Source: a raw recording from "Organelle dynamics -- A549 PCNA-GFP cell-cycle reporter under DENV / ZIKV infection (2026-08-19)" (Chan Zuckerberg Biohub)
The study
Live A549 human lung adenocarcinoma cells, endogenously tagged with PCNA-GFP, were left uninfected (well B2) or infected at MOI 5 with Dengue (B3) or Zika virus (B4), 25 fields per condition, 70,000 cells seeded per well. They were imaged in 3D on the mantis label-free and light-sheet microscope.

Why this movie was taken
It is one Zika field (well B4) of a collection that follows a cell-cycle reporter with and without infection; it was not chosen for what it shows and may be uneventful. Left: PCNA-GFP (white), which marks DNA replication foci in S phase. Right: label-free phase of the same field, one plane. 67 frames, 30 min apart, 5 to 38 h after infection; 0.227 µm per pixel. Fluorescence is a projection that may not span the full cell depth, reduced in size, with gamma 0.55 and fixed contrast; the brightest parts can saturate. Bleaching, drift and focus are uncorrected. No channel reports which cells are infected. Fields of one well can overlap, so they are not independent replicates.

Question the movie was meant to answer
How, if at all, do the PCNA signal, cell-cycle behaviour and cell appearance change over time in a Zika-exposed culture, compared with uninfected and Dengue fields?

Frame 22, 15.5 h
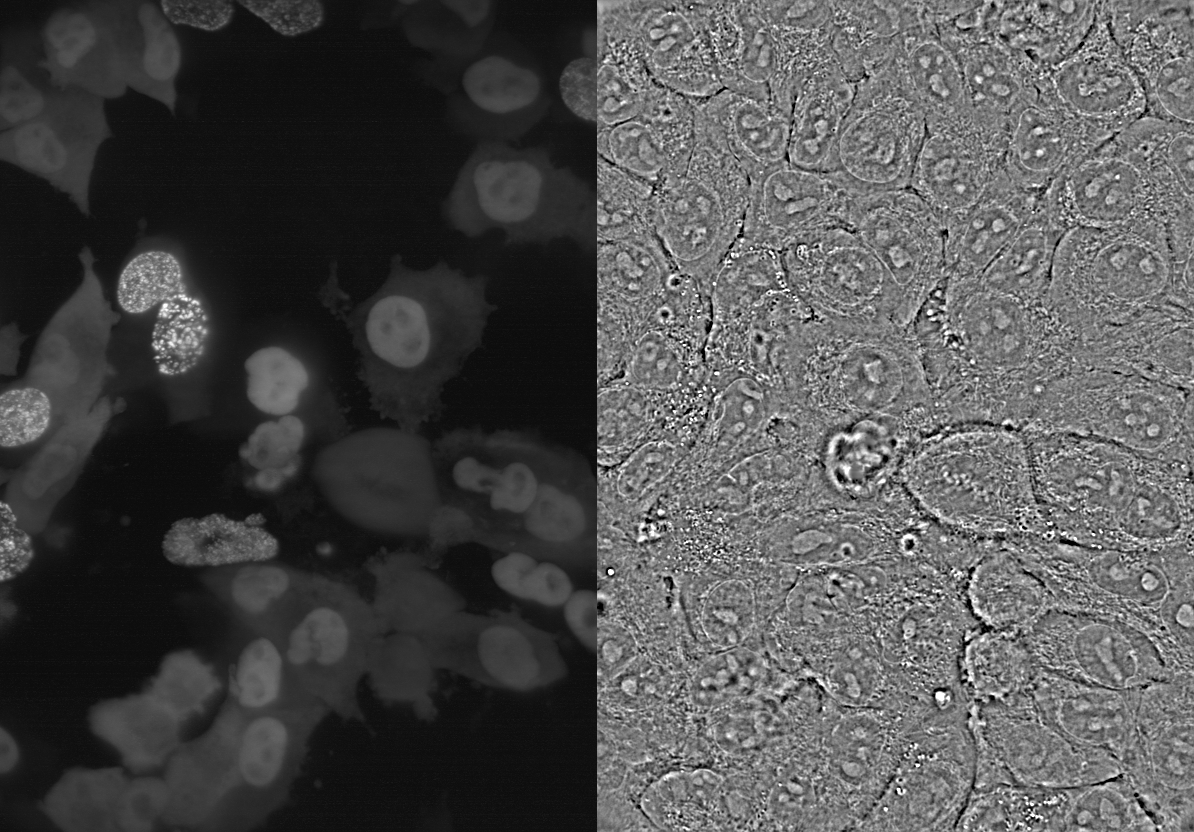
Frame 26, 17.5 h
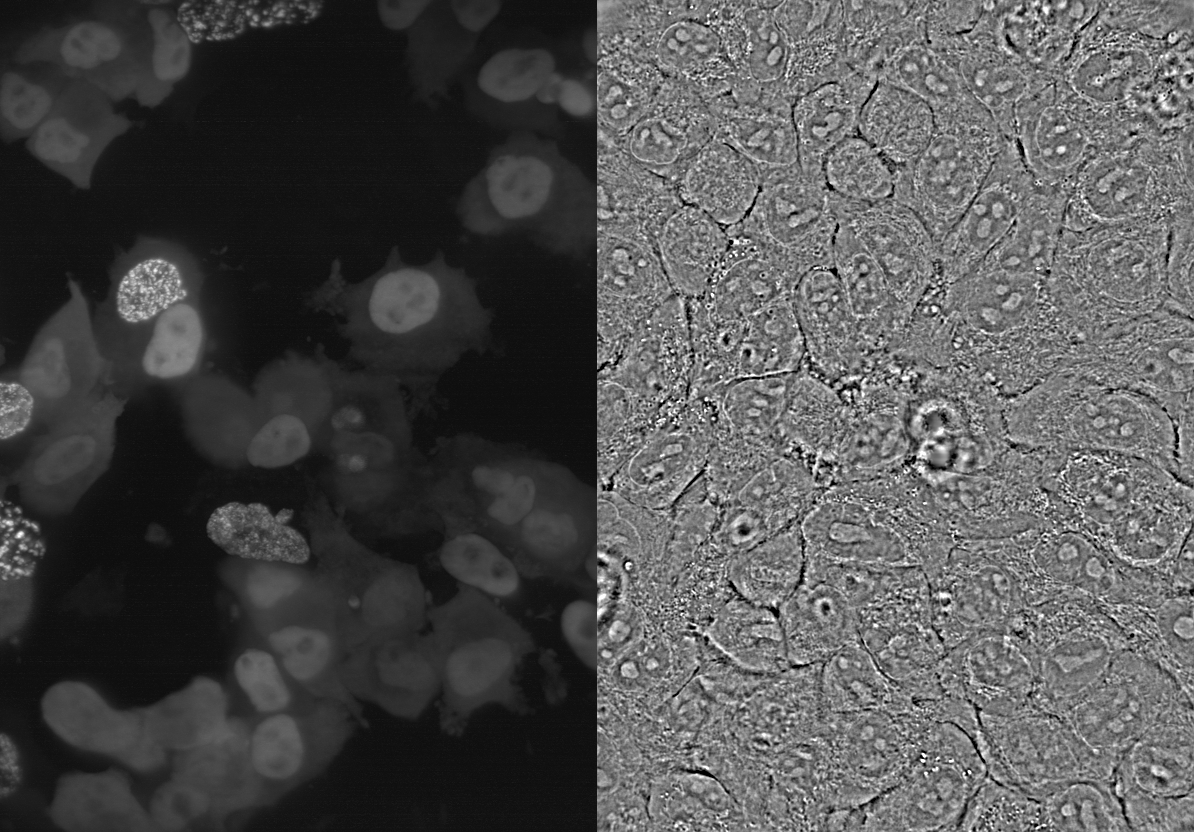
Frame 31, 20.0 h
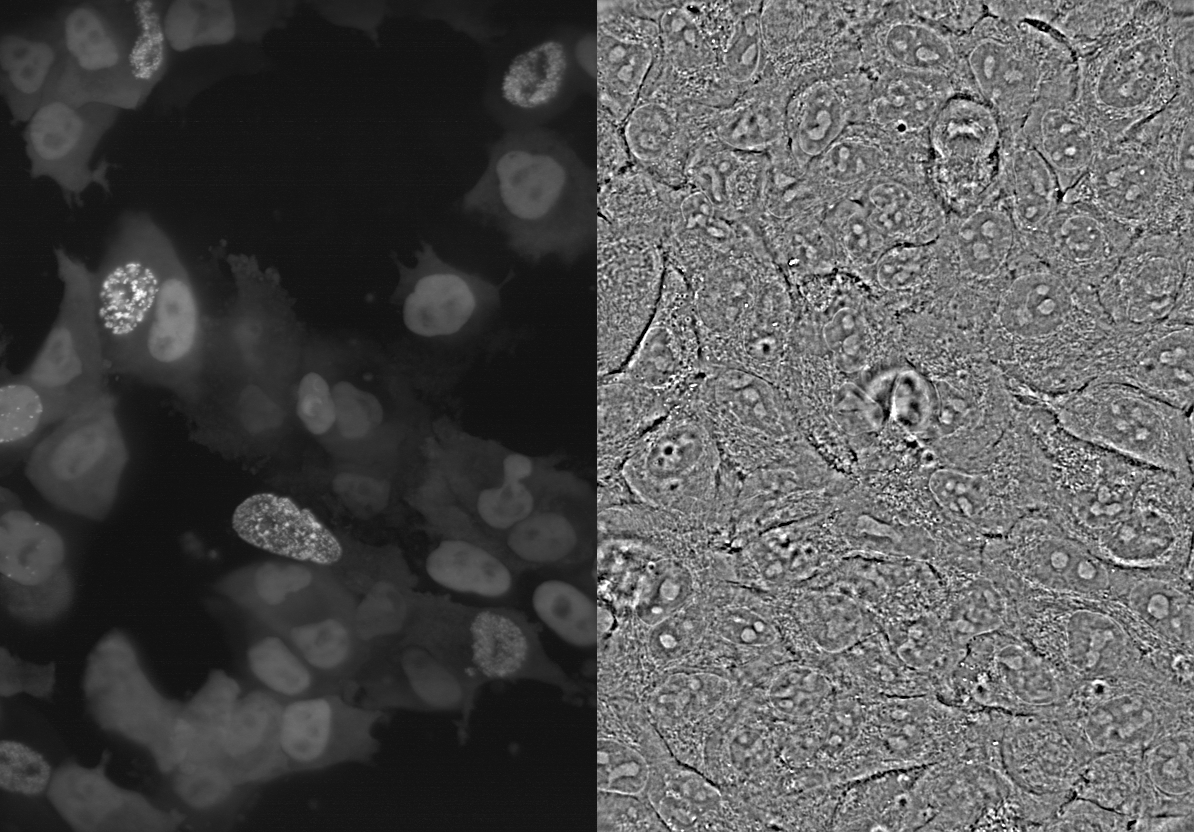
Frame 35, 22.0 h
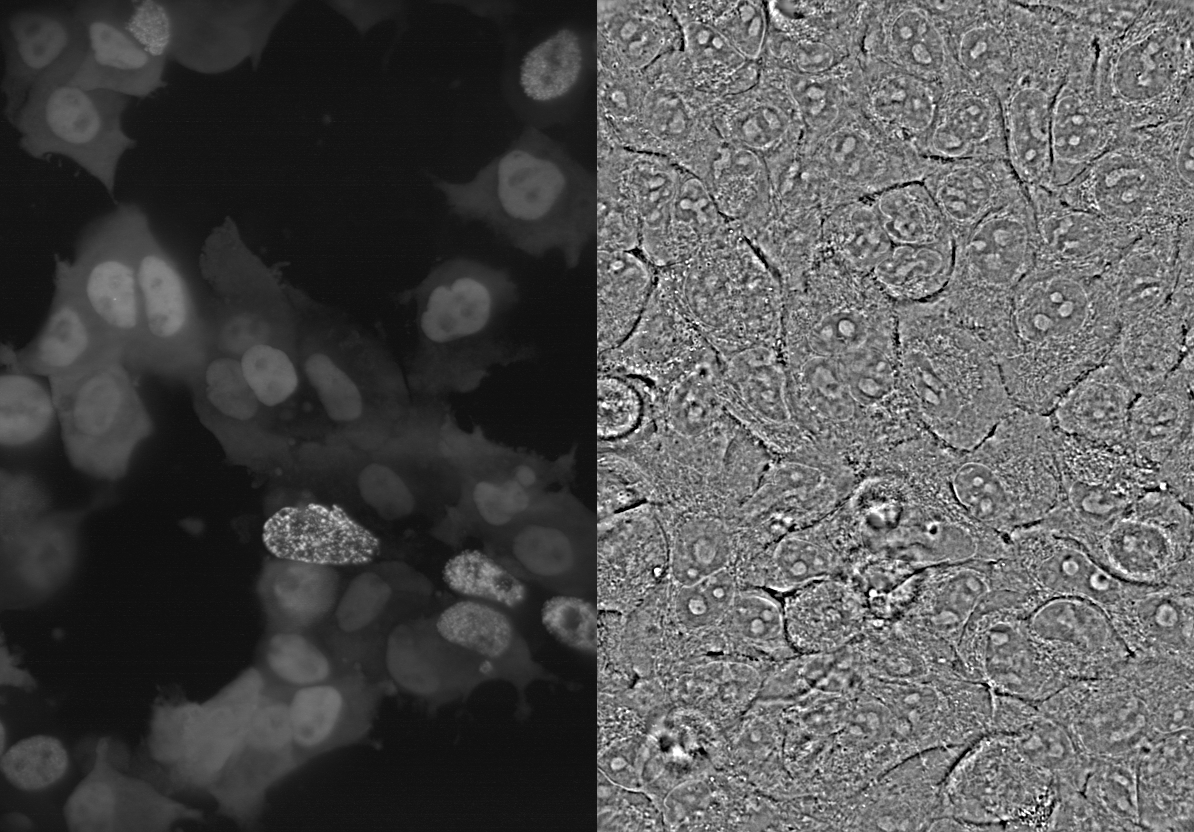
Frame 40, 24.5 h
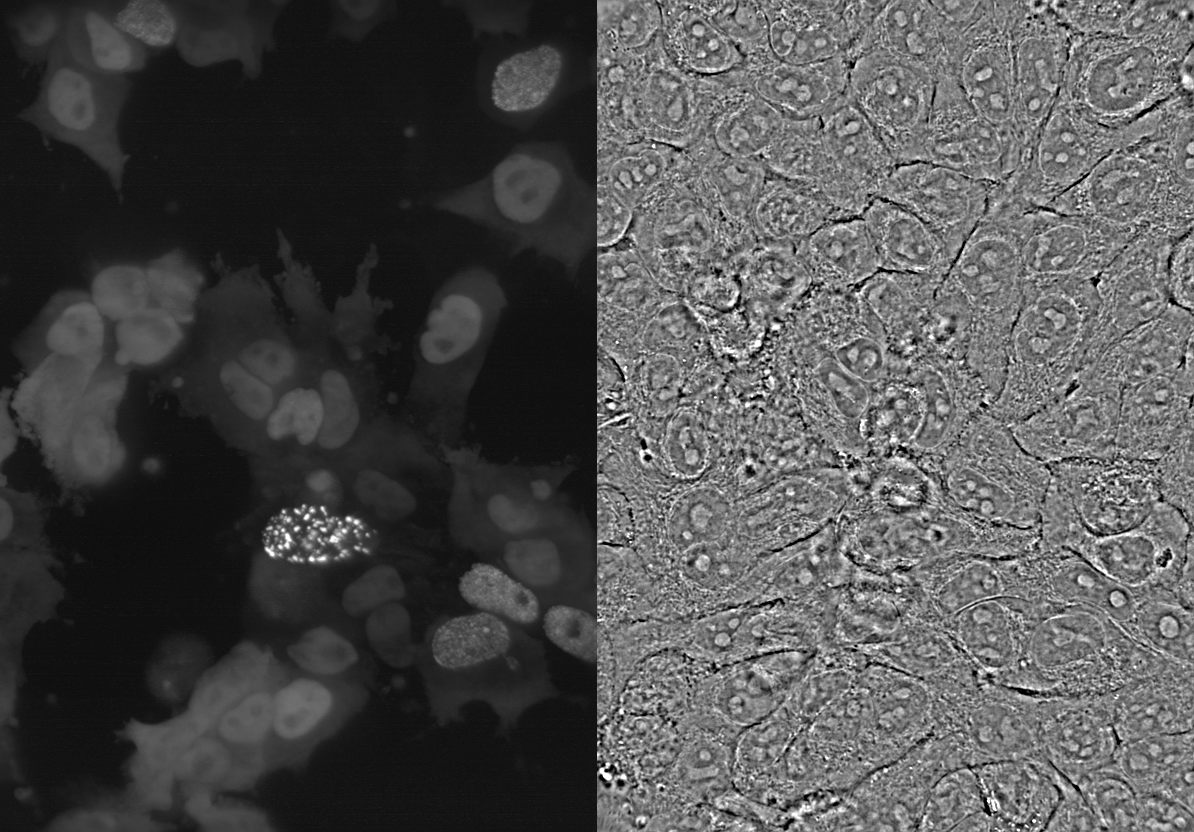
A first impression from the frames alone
Several later divisions leave PCNA spread through the cell for hours, unlike the early divisions. The 6.5 h and 10 h daughters show PCNA-bearing nuclei within about 1 to 1.5 h, although cytoplasmic PCNA remains substantial. The 15 h daughters show none for at least 5 h, the irregular nucleus's daughters none for 7 h, and the binucleate cell's progeny remain largely diffuse lobes to 38 h. PCNA normally returns to the nucleus as envelopes reseal and import restarts. A failure that grows with time could reflect faulty envelope reassembly, chromosome errors or impaired import. Flavivirus proteases are reported to damage nuclear pore proteins, so a viral cause is possible but speculative. The 16 to 17.5 h central daughters do rebuild dim nuclei, so the defect is not universal. Overlapping cytoplasm and limited projection depth could also hide nuclei.

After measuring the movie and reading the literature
Nuclei refill slowly after some late divisions
In one Dengue and two Zika films, 5 of 7 divisions at about 21-31 hours gave daughters whose new nuclei were not visibly filled with a DNA-replication protein within two hours (a sixth was mixed), against 0 of 8 in three uninfected films, but crowding, odd parent cells and the small hand-picked sample mean the cause is unknown.

What could not be tested comes first: no channel marks infection, envelope, pores or import, and only a projection was available. Two automated detectors failed to separate infected from uninfected daughters. What follows rests on scoring by eye and hand-placed patches.

PCNA floods the cell at mitosis and returns to the nucleus in G1. I scored divisions at about 21-31 h. In three uninfected movies, 8 of 8 showed PCNA-enriched nuclei by about 2 h. In three infected movies, 1 of 7 did in both daughters, 1 was mixed and 5 did not. Six earlier infected divisions took about 0.5-1.5 h, and two more about 2 h. Elapsed filming time or bleaching is therefore not enough.

The count shrinks on inspection. Three of the five slow divisions, all Zika, had binucleate or irregular parents. The irregular nucleus's daughters (31 h) showed no enriched nucleus for 7 h, but debris and overlap complicate them. The lower-right daughters were followed only 2.5 h. The 15 h daughters, said to lack nuclei for at least 5 h, show faint ones at 3.5-4 h. The early example at 10-11 h was only faint at 2 h.

The two cleaner cases are both in one Dengue field. After frame 34, paired bodies visible in phase were slightly darker than cytoplasm at 2 h (0.86, 0.91), about equal at 4-5 h and clear at about 8-9 h. After frame 38 nuclei appeared by eye at about 4-5 h, yet patches at 2.5 h read 3.29 and 2.50, against delay; I suspect thin lamella, unverified. Control ratios at 2-2.5 h ranged from 1.19 to 5.76, overlapping slow cells.

The projection could have produced part of this: it may miss depth, mixes overlapping cells, and lets thickness set the ratio. Phase is one plane, so a nucleus there may belong to a PCNA-negative neighbour. Gamma was undone for ratios and saturation was not involved in the diffuse sheets.

I keep delayed recovery of import as the leading reading at about 40%, with crowding and abnormal mitosis about 25% each. A viral mechanism is untested.

The nearest opened paper, PMC7354628, reports nucleoporin and envelope damage in DENV and ZIKV infection; PMC5180086 reports abnormal Zika mitoses. I found no report of delayed PCNA return after division. The record reports none. The archive's 3D stacks and lineages across 75 fields could settle whether the delay is real.

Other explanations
1) Crowding, overlap and projection (about 25%): infected fields look denser and sheets spread over PCNA-negative cells; phase nuclei beneath a sheet may belong to a neighbour. Against: the Dengue frame 34 bodies appear as a mirrored pair in the sheets and later match PCNA-rich nuclei, but identity was not tracked frame by frame.
2) Abnormal mitosis of binucleate or lobed parents (about 25%): explains 3 of 5 slow cases, including the cell in 0019 that died with a PCNA-poor centre (0.57, 0.61). Against: Dengue frame 37-38 had an ordinary metaphase plate and bipolar split.
3) Normal spread or low PCNA in early G1 (about 10%): control 0003 reached 1.44 at +2 h and 1.88 at +5 h; control 0041 1.19 at +2.5 h. Against: every scored control nucleus was visible by +2 h.
4) Bleaching, focus or display: unlikely, as neighbouring nuclei are sharp in the same frames and contrast is fixed.

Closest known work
Nearest opened: PMC7354628 (passages): DENV and ZIKV alter nucleoporins and envelope integrity in Huh-7 (24-48 h; NS2B3 implicated). Same: both viruses, similar time, a pathway that could slow import. Differs: fixed and bulk assays; the passages read show no division or PCNA return.
PMC5180086 (passages): live imaging shows Zika raises lagging chromosomes, micronuclei, multipolar spindles and progeny death in neural progenitors. This already covers the abnormal-mitosis rival. Differs: H2B marker, no import or PCNA read-out in the passages read.
PMC11796389 (passages): Zika NS4A-ANKLE2 link; its reference list cites ANKLE2/LEM4 loss impairing post-mitotic BAF and lamin A return. Differs: about replication; only reference-list text matched my search words.
PMC11379398, PMC11835388, PMC5201015 (not opened; abstracts): ANKLE2 or SIRT2 perturbation causes nuclear reassembly defects, without virus.
PMC5464964 (passages): endogenous PCNA reporter; PCNA disperses at envelope breakdown. No infection.
Left as new, if real: a live, single-cell delay of PCNA return after division in late DENV or ZIKV cultures.

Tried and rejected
Disc-versus-ring search scored sheet edges like nuclei: irregular-nucleus daughters 1.3-2.25 against controls 1.2-3.0. Elliptical boundary search: irregular daughters 1.27-1.90, Dengue frame 34 mostly 1.28-1.56, Dengue frame 38 1.26-1.50 to +7 h then 2.0-2.1, 15 h cell 1.20-1.29 apart from 1.99 at +3.5 h; but controls 0041a 1.18-1.49 and 0003 1.15-1.33 to +2 h overlap them. Neither test separates the groups. Hand patches: the 0.59 at +4.5 h for the 11 h cell, which would have favoured delay, was discarded as misplaced; the Dengue frame 38 values 3.29, 2.50 (+2.5 h) and 1.74 (+5 h), which go against delay, are reported but judged unreliable; control 5.76 judged inflated. No patch was re-placed after seeing results. 'None for at least 5 h' at 15 h rejected. Debris-made dark holes not counted as exclusion. No statistics: few events, by-eye selection, non-independent fields. Edge divisions (for example movie 0059 frames 64-67, Zika 0019 right edge near frame 39, Dengue left sheet near frame 35) were not scored.

